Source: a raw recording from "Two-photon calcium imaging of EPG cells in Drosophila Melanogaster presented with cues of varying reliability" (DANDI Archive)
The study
EPG neurons are the head-direction cells of the Drosophila central complex; their axons tile the protocerebral bridge, a handlebar-shaped row of glomeruli, each half mapping the full circle of directions. The authors image them in head-fixed walking flies to ask how cue reliability shapes the head-direction signal and how cues are combined and learned.

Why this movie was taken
It belongs to closed-loop sessions (cue moves with the fly's turns) whose visual contrast changes every 200 s. Adult female fly 14, 60D05/GCaMP7f, on an air-supported ball; two-photon imaging, brighter meaning more calcium. The bridge runs across the frame. Top: fluorescence, mean of 12 planes (depth is lost). Bottom: rise above each pixel's 20th percentile in this clip; leftover brain movement also shows. Three volumes averaged per frame, about 0.33 s apart, 0 to 59.46 s. In-plane motion corrected, smoothed; bleaching uncorrected; view may be rotated or mirrored; no scale. Darkness until 19.8 s, then dim stripe. Cumulative heading on the ball (degrees): 0 at 0 s, -135 at 6, -189 at 12, -247 at 18, -216 at 24, -316 at 30, -334 at 36, -326 at 42, -325 at 48, -374 at 54, -411 at 58.5.

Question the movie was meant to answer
How is EPG activity distributed along the bridge over time, and does its position, extent or brightness relate to the fly's turning or the cue switch?

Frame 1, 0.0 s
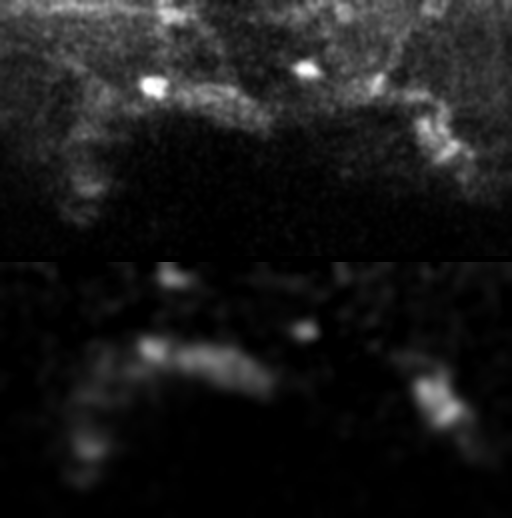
EPG neurons carry the fly's sense of direction. In other work, each receives input in one wedge of the ellipsoid body and sends its axon to one glomerulus of the protocerebral bridge. Local excitation and global inhibition, attributed to Delta7 neurons in the bridge, to ring neurons or to both (still debated; PMC10353971), keep one bump of activity alive in the ring, which the bridge shows as two copies, one per half. PEN neurons push the bump as the fly turns, and visual ring neurons anchor it to cues. The experiment tests how this signal fares in darkness and then with a dim stripe.

The fly is now in darkness, so any heading signal must be sustained by recurrent activity and self-motion. GCaMP7f already reports uneven calcium. One half is active along a broad medial stretch, with a weaker patch near its lateral tip, while the other half has a compact patch in its lateral arm and a nearly silent medial part. That medial-lateral pairing fits two bump copies about one half-bridge apart. Because the two ends of each half code neighbouring directions, the weak lateral patch may be the same bump wrapping around. The compact bright spot at the outer end of the broad medial stretch lies in line with the bridge and is probably part of it; the one just above the other half, near the midline, is more likely an EPG cell body or neurite. One frame cannot show whether the pattern follows heading.

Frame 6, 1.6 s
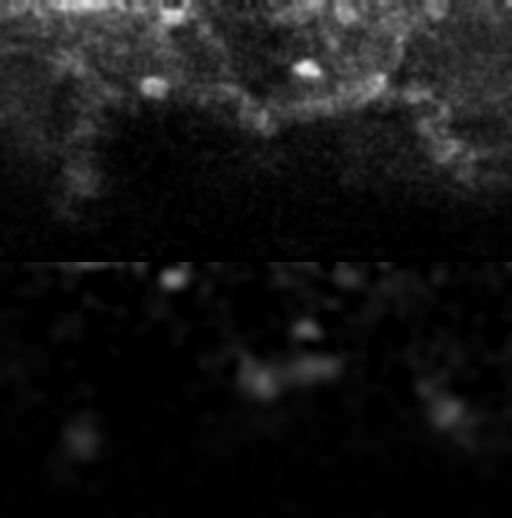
The EPG bump moves along the bridge in darkness, so the ring is updating its heading estimate without a visual cue. In the half that began with a broad medial stretch, activity withdraws from the outer part within about 0.3 s and concentrates next to the midline. The other half's lateral patch drifts slightly toward its tip, while that half's medial glomeruli, nearly silent before, become weakly active. Both copies therefore shift the same way across the bridge, by roughly two glomeruli, and the new medial activity fits wrap-around from the lateral end. PEN neurons carrying turn signals probably drive this: the fly's heading is already -85° at 1.5 s, close to the angle the bump has covered.

The bump also dims, but unevenly. In the first step the half with the medial stretch loses about two-thirds of its signal, out to its tip, while the other half loses about a fifth. A ring-wide loss of drive, for instance through slower walking, should weaken both halves, so local brain movement on one side probably contributes.

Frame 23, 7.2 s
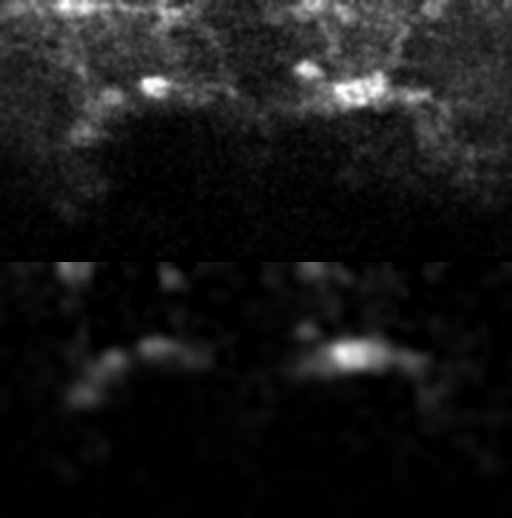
The EPG ring moves its bump to a new direction in darkness and drives it harder. Until 3.6 s both copies stay dim and only rock: by about 3 s they slip back by less than a glomerulus, as the fly turns back from -85° at 1.5 s to -43° at 3 s. Between 3.9 and 4.6 s, activity fades beside the midline in one half and in the lateral arm of the other; the first half's lateral arm lights up instead, and the second half's medial glomeruli brighten strongly. This fits each copy wrapping around its half, and it comes as heading reaches -115° at 4.5 s. The copies then creep until 6.2 s before advancing the same way by 7.2 s: one from its arm toward the midline, the other away from it.

The fly turns to -135° at 6 s and -175° at 7.5 s, so PEN-driven updating is likely. The bump covers roughly 150° of its map since 1.6 s, however, against about 85° of turning, so the ring overshoots or drifts without a cue. The rising calcium may reflect faster walking, which raises the EPG bump in other work (PMC5440168). The copies remain unequal, one compact and bright, the other weaker and broader.

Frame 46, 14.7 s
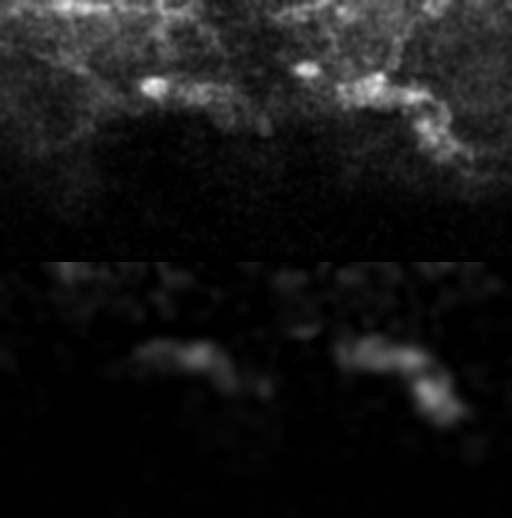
The EPG ring first holds its heading estimate in darkness, then shifts it in one quick step that the fly's turning does not explain. From 7.2 to 12.1 s, both bump copies stay in much the same glomeruli, while the fly's heading moves only from -175° to -143° and back to -189°; recurrent excitation probably sustains them. The weaker half flares from about 7.5 to 9.1 s and again from 12.4 to 14.0 s, while the other copy hardly changes. Each flare starts and stops within about 0.3 s, and the first ends with all of that arm, including its quiet tip, losing signal together. This suggests that the arm moves in and out of the imaged depth more than a change in shared drive.

Between 13.4 and 14.7 s, both copies move the same way across the bridge. One empties its lateral arm and concentrates closer to the midline; the other leaves its innermost glomeruli and spreads into its lateral arm. This continues the direction seen by 7.2 s, by nearly two glomeruli. Yet the fly turns back at this time, from -210° at 13.5 s to -175° at 15 s. Plain path integration would have moved the bump the other way, so drift of an unanchored ring is more likely, though a fast turn between heading samples could be missed.

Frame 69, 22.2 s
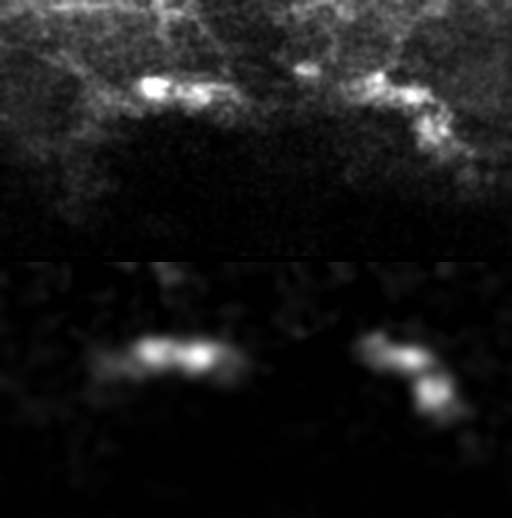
The EPG ring holds its heading estimate within a narrow range as the stripe appears. Both bump copies stay in much the same glomeruli, one medial and the other running from its medial stretch into its lateral arm. Between 17.0 and 18.3 s they move forward, by about a glomerulus in the arm copy and less in the other, and by 18.9 s they move back. That matches the fly's quick turn from -156° at 16.5 s to -247° at 18 s and back to -149° at 19.5 s, although the bump travels less far. The later slight shift backward, after 21 s, comes as the fly turns from -152° to -206°, so it opposes the turn. The dim stripe forces no visible jump; perhaps it agrees with the ring's estimate or drives ring neurons too weakly to reset it.

Calcium rises by 17.3 s, falls from about 18.9 to 20.9 s, then recovers strongly in both halves. Because the fall precedes the stripe, the stripe cannot have started it. The recovery begins more than a second after onset and could reflect visual input, walking-related drive or focus.

The nearly equal copies argue against uneven labelling as the reason for their earlier inequality. The bright spot in line with the medial stretch brightens with neighbouring glomeruli, as expected if it is part of the bridge.

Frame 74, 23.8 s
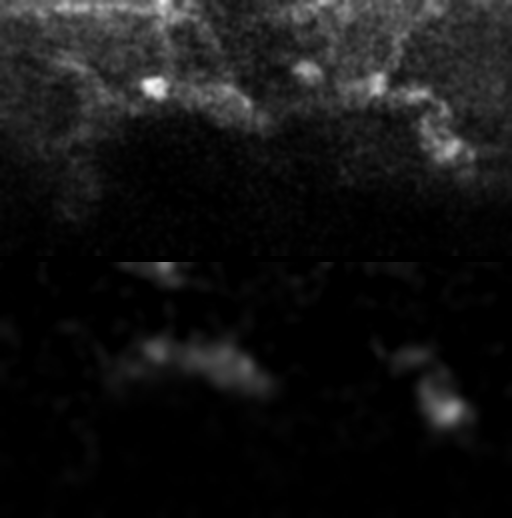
The EPG ring moves its bump again in the direction it took in darkness, while its drive falls. Both copies stay strong until 22.5 s, with at most a slight shift the opposite way. By 22.9 s both have dimmed, and by 23.8 s one slides toward the midline while the other vacates its medial glomeruli and settles in its lateral arm. The matching shift, roughly one glomerulus, argues for a real update rather than fading alone.

The fly hardly turns during the shift, from -206° at 22.5 s to -216° at 24 s. It had turned there from -152° at 21 s without the bump following, so the ring may be catching up late; drift or a pull from the stripe remain possible.

Calcium drops although the stripe stays on, so the stripe's presence alone does not sustain the stronger activity. Because both halves lose signal over more than a second, a real fall in EPG drive, perhaps with slower walking, is more likely here than local brain movement.

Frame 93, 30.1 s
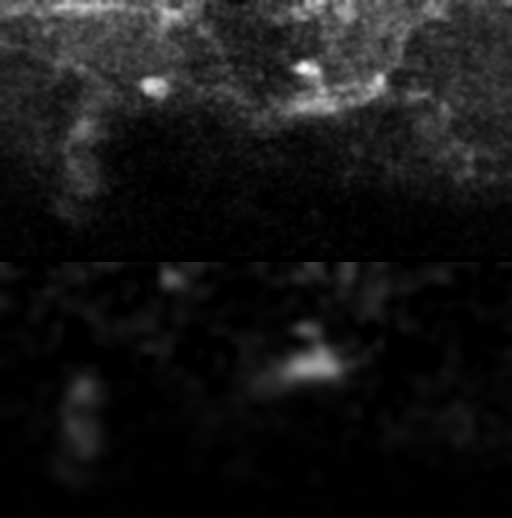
The EPG ring holds its heading estimate, then carries the bump through a wrap-around as the fly turns. Until 26.8 s both copies keep nearly the same glomeruli, with only a dip and recovery in calcium, while heading stays between -216° and -196°. At 28.1 s each half becomes weakly active at both ends, as expected when a copy crosses the map's edge. By 30.1 s one copy has left the midline for its lateral arm and advanced up it; the other has left its arm for medial glomeruli.

The bump covers roughly three glomeruli, about 130° of its map, as the fly turns 120°, from -196° at 27 s to -316° at 30 s. PEN input and the moving stripe could both drive so close a match. Yet the pattern resembles that at about 4.9 s, despite roughly 200° of net turning since then, so the bump's offset from heading has changed, mostly in darkness, through drift or imperfect gain.

The spot above the newly active medial glomeruli brightens slowly from about 25 s, well before they do, so it gives little sign of being their neurite.

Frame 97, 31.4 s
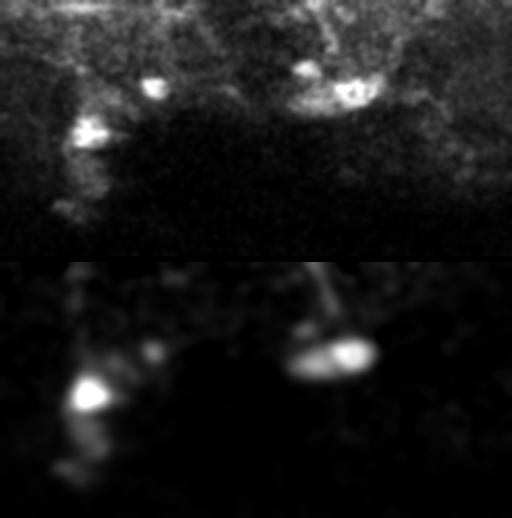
The EPG ring nudges its bump onward in the same direction as its signal climbs. The lateral-arm copy responds first: between 30.1 and 30.7 s its calcium signal climbs steeply, most in the inner part of the arm but out to the tip as well, while the other copy hardly brightens. So sudden a gain on one side suggests that local brain movement adds to any change in drive. By 31.0 s a neighbouring glomerulus farther from the midline joins the second copy, and at 31.4 s it outshines the inner one. This looks like a handover between adjacent EPG groups, as expected when PEN input strengthens one flank of the bump.

The step is about one glomerulus, which would represent roughly 45° if eight glomeruli cover the circle. The fly turns from -316° at 30 s to -345° at 31.5 s, so the turn and slightly lagging calcium account for most of it.

The second copy's later brightening fits stronger recurrent, walking-related or visual drive. A thin process above it, probably an EPG neurite, also becomes clearer, though a focus shift may contribute.

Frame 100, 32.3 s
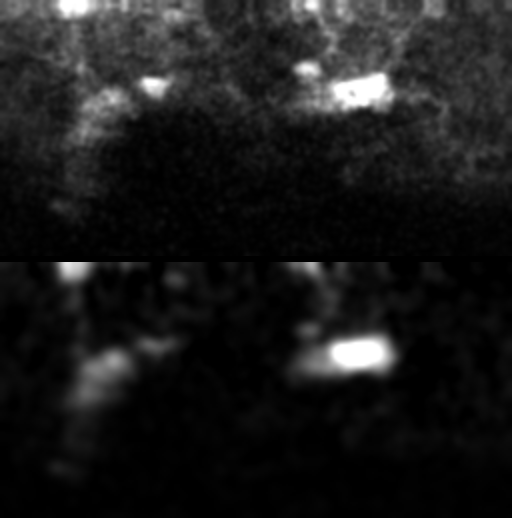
The EPG ring edges its bump on by at most about half a glomerulus, again in the direction that usually goes with turns toward more negative heading. Both copies hold nearly still until 31.7 s. By 32.0 s, the lateral-arm copy recruits the neighbouring glomerulus nearer the midline while the original one stays bright, and in the other half activity concentrates in the outer glomerulus as the inner one fades. By 32.3 s the second copy reaches a little farther outward. This matched movement could be a handover between adjacent EPG groups driven by PEN input.

The fly gives little reason for it: heading is -345° at 31.5 s and -335° at 33 s, a slight turn the other way. Late-clearing calcium from the previous turn, a brief unsampled turn, drift or a visual correction remain possible.

In the last step, the arm copy loses more than half its signal while the other copy stays as bright. The loss is steepest toward the arm's tip, which was hardly part of the bump, and mildest near the midline. A shared drive cannot easily explain that; the arm probably tilts out of the imaged depth.

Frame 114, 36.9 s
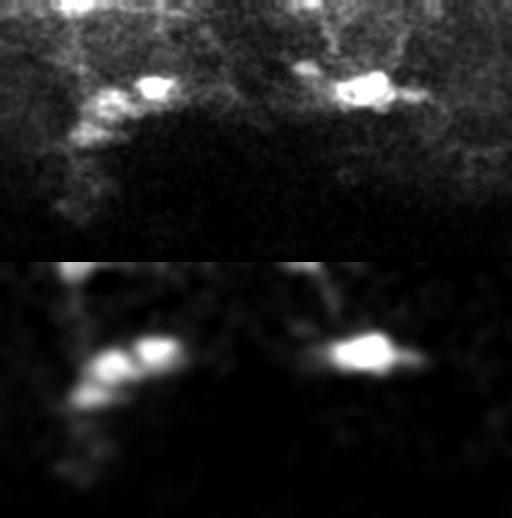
The EPG ring keeps its bump within about one glomerulus, and the bump's wobble follows the fly's small turns. By 33.0 s both copies dim and slip back, one down its lateral arm and the other toward the midline, so the advance at 32.3 s reverses at once. They step forward at 34.6 s, sit back again at 35.3 and 36.3 s, and move forward once more by 36.9 s. Heading goes from -335° at 33 s to -351° at 34.5 s, back to -334° at 36 s and on to -380° at 37.5 s, so each swing has the direction expected of PEN-driven updating.

The bump's outline and neighbouring processes alternate in step with it, so small brain movements probably contribute to the exact shape.

The arm copy brightens strongly between 34.6 and 35.3 s and stays bright, while the other half, already near the top of the display range, changes little. The arm's quiet tip brightens too, so a tilt bringing the whole arm into the imaged depth is at least as good an explanation as stronger recurrent, walking-related or visual drive.

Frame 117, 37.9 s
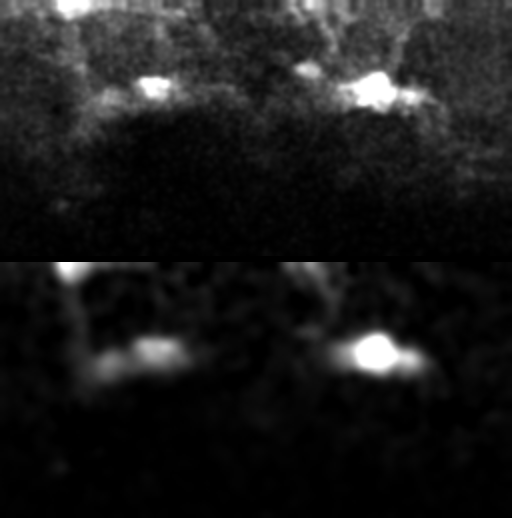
The EPG ring advances its bump as the fly turns, while its two copies come to differ sharply in calcium signal. By 37.2 s all three active glomeruli in the arm copy have dimmed steeply, while the other half keeps a strong core. EPG neurons feeding the two halves sample the same ring bump, so a ring-wide loss of drive should weaken both. Local inhibition in the bridge could act on one side, but the silent tip of the arm dims too and within the same 0.3 s, so a slight tilt of the brain is more likely. A saturated display may also hide some dimming in the bright copy.

At 37.9 s the arm's outermost active glomerulus fades as its inner one brightens, and the other copy moves outward. This matched step, somewhat under one glomerulus, takes the bump beyond the recent wobble. The fly turns from -334° at 36 s to -380° at 37.5 s, an angle of about one glomerulus, so PEN input and the moving stripe could have driven it.

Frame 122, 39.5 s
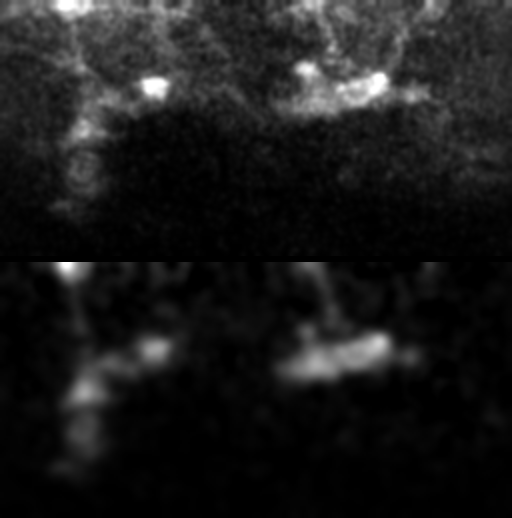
The EPG ring swings its bump back against the direction that has dominated so far, while the peak weakens and spreads. Both copies hold nearly still until 38.9 s. By 39.2 s the arm copy fades and its tail reaches outward. At 39.5 s two nearly silent glomeruli farther out in that arm are active, while the other half recruits glomeruli next to the midline and its bright core collapses.

The matched shift, a little over one glomerulus in each half, exceeds the recent wobble. Brain movement alone is unlikely to explain it, since nearby neurites stay in place. The fly has turned back, from -380° at 37.5 s to -359° at 39 s and -352° at 40.5 s, and PEN input during such a turn would push the bump this way. The bump moves farther than the fly, so drift or a pull from the stripe may add to it.

The older glomeruli stay partly lit, probably because calcium and GCaMP7f decay slowly, which would broaden a fast-moving bump. The copies are now nearly equal, so the earlier imbalance was transient.

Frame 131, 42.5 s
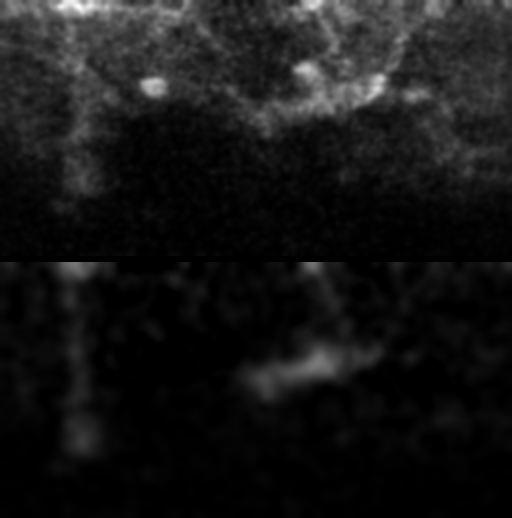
The EPG ring first sharpens its bump, then moves it against the dominant direction as the fly turns back. Between 39.5 and 41.2 s the arm copy concentrates in one bright glomerulus while its inner and outer neighbours fade, and the other half gathers into a compact core. Recurrent excitation with broad inhibition could narrow the bump this way; the fading neighbours may also be slowly clearing calcium.

The arm copy then dims steeply within about 0.3 s, the other half much less. Because the outer arm dims with it, local brain movement probably adds to this mismatch. From 41.8 to 42.5 s both copies weaken: the arm's formerly bright glomerulus falls nearly silent as activity appears farther out, and the other half reaches the midline. This matched step, about one glomerulus, supports a real shift.

The fly turns from -352° at 40.5 s to -326° at 42 s and is at -275° by 43.5 s, so the bump moves as PEN input or the moving stripe would drive it. Even a weakening bump is therefore still following the fly.

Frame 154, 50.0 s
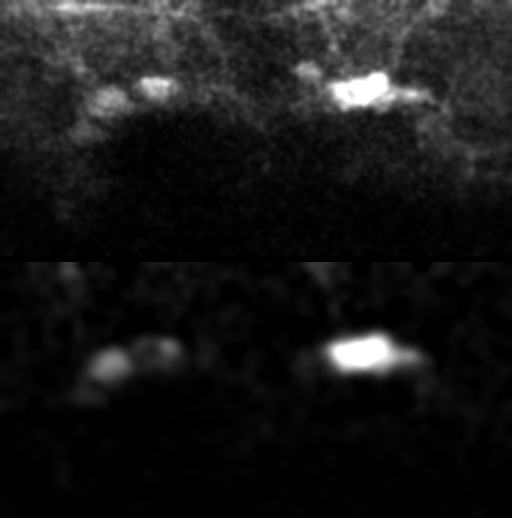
The EPG ring swings its bump to the map's edge and back as the fly turns out and back, then drives it strongly onward. From 42.5 to 45.1 s the weak bump continues against the dominant direction: one copy shrinks onto the midline while the other retreats to its arm's tip. By 46.4 s each copy has largely wrapped around, leaving activity in one half's medial glomeruli and a bright patch far out in the other half's arm. A second later both copies are back near their 42.5 s glomeruli.

The fly does the same: heading goes from -326° at 42 s to about -276° from 43.5 to 46.5 s, then returns to -325° at 48 s. PEN neurons and the moving stripe could both carry this turn to the bump. The bump keeps drifting slowly outward while heading is steady, perhaps because it is so weakly driven.

Between 48.7 and 50.0 s both copies advance about two glomeruli in the dominant direction, as the fly turns to -355° at 49.5 s. That turn is only about 30°, so the bump overshoots, or corrects its offset. Calcium surges in one half but rises only modestly in the other. Stronger walking-related or recurrent drive may contribute, but the inequality leaves room for local inhibition or tilt.

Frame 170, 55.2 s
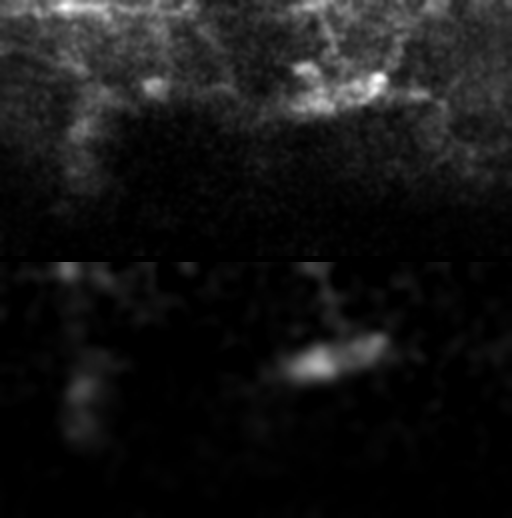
The EPG ring moves its bump back, restores it, then swings it farther against the dominant direction as the fly turns back and calcium falls. By 51.0 s the arm copy has shifted less than a glomerulus toward its tip, while the other extends toward the midline. Both hold nearly there until 53.9 s, with heading almost steady at -353° to -359° before reaching -374° at 54 s; at 54.2 s the bump advances and is close to its 50.0 s position.

Within the next second, the arm copy drops into outer glomeruli and the other recruits glomeruli beside the midline. This matched shift, between one and two glomeruli, accompanies a brief reverse turn, from -374° at 54 s to -338° at 55.5 s. Its direction is what PEN input or the moving stripe would produce, although the bump moves about twice as far as the fly.

The copies trade brightness before this step: the arm copy gains as the other dims, then the reverse. Local inhibition could cause that, but so could a tilt of the arm. Both copies finally weaken while nearby neurites stay clear, so a real fall in EPG drive is more likely than general defocus.

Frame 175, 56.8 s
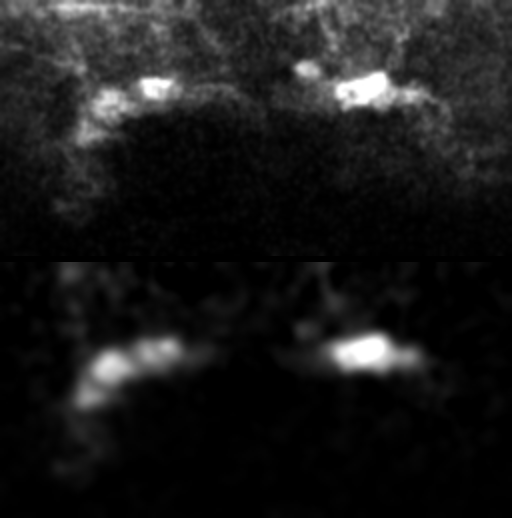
The EPG ring carries its bump back in the dominant direction and drives it strongly again. The shift begins weakly: by 55.9 s the arm's outermost activity has faded as its inner part lights up, and in the other half calcium jumps from the glomerulus beside the midline to its outer neighbour. That jump partly reverses at 56.2 s, so brain movement may have exaggerated it. The decisive change follows: by 56.5 s the arm copy recruits glomeruli nearer the midline, and by 56.8 s the other copy has nearly vacated its inner glomerulus and reaches farther outward.

This matched move, about one and a half glomeruli or 60° of the map, undoes most of the swing seen by 55.2 s and closely fits the fly's turn of 65°, from -338° at 55.5 s to -403° at 57 s. PEN input and the moving stripe could both contribute.

Calcium climbs in both halves, consistent with shared walking-related or recurrent drive, but the arm copy's threefold jump at 56.5 s is not matched in the other half, so tilt probably adds to it. The arm copy is broader, perhaps because earlier-active glomeruli still clear calcium. The spot there brightens with its neighbours again, as expected of bridge terminals.

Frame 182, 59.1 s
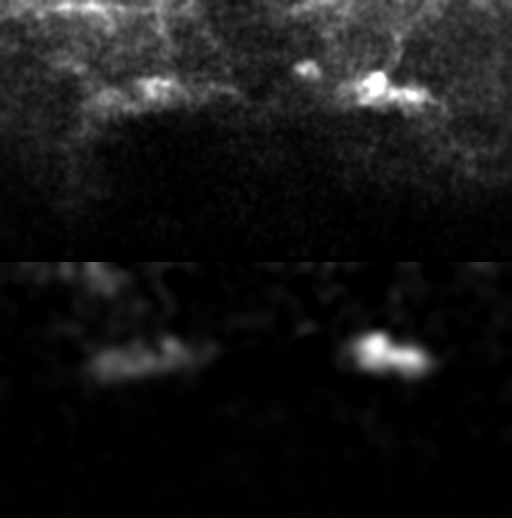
The EPG ring edges its bump less than one glomerulus farther in the dominant direction and lets it narrow, then holds it while drive ebbs. By 57.5 s the arm copy has largely lost its outermost active glomerulus as its inner ones brighten, and the other copy has given up its inner edge. From 58.2 s that second copy occupies two neighbouring glomeruli, with the outer one gaining weight by 59.1 s. Heading changes as little, from -403° at 57 s to -411° at 58.5 s, so the small shift may be the calcium signal catching up with the preceding turn. The trailing glomeruli fade over several frames, consistent with calcium clearing behind a moving bump, as I suggested at 56.8 s.

Calcium falls gently in both halves until 58.8 s, perhaps with slower walking. The arm copy then loses roughly half its signal within 0.3 s while the other stays bright. Because the silent outer arm and nearby neurites also blur then, local tilt or defocus is more likely than one-sided inhibition.

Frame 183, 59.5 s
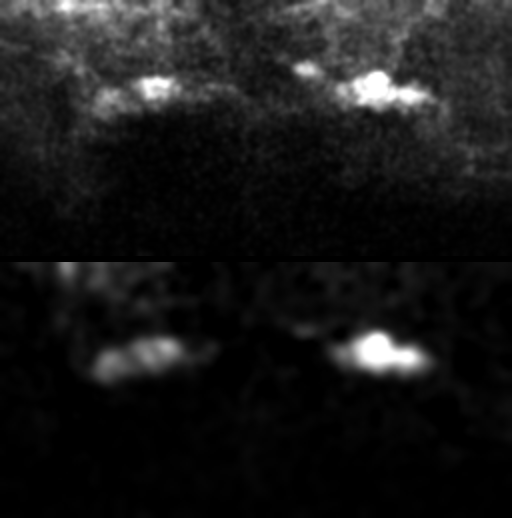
The EPG ring holds its heading estimate in place while calcium rises in both bump copies. The arm copy regains part of the signal it lost at 59.1 s, and its glomeruli separate more clearly again. The other copy brightens most in its inner glomerulus, with a faint shoulder toward the midline. That shoulder could hint at a small shift against the dominant direction, but the arm copy shows no clear matching move, and the change is no larger than the usual wobble.

Recovery within about 0.3 s supports a brief tilt or focus change behind the arm copy's dip. Yet the fine process above the other copy now blurs as that copy brightens, so sharper focus there is unlikely to explain its gain; a modest rise in shared recurrent or walking-related drive probably contributes. The copies remain unequal, so brightness in one half alone is a poor measure of bump strength.

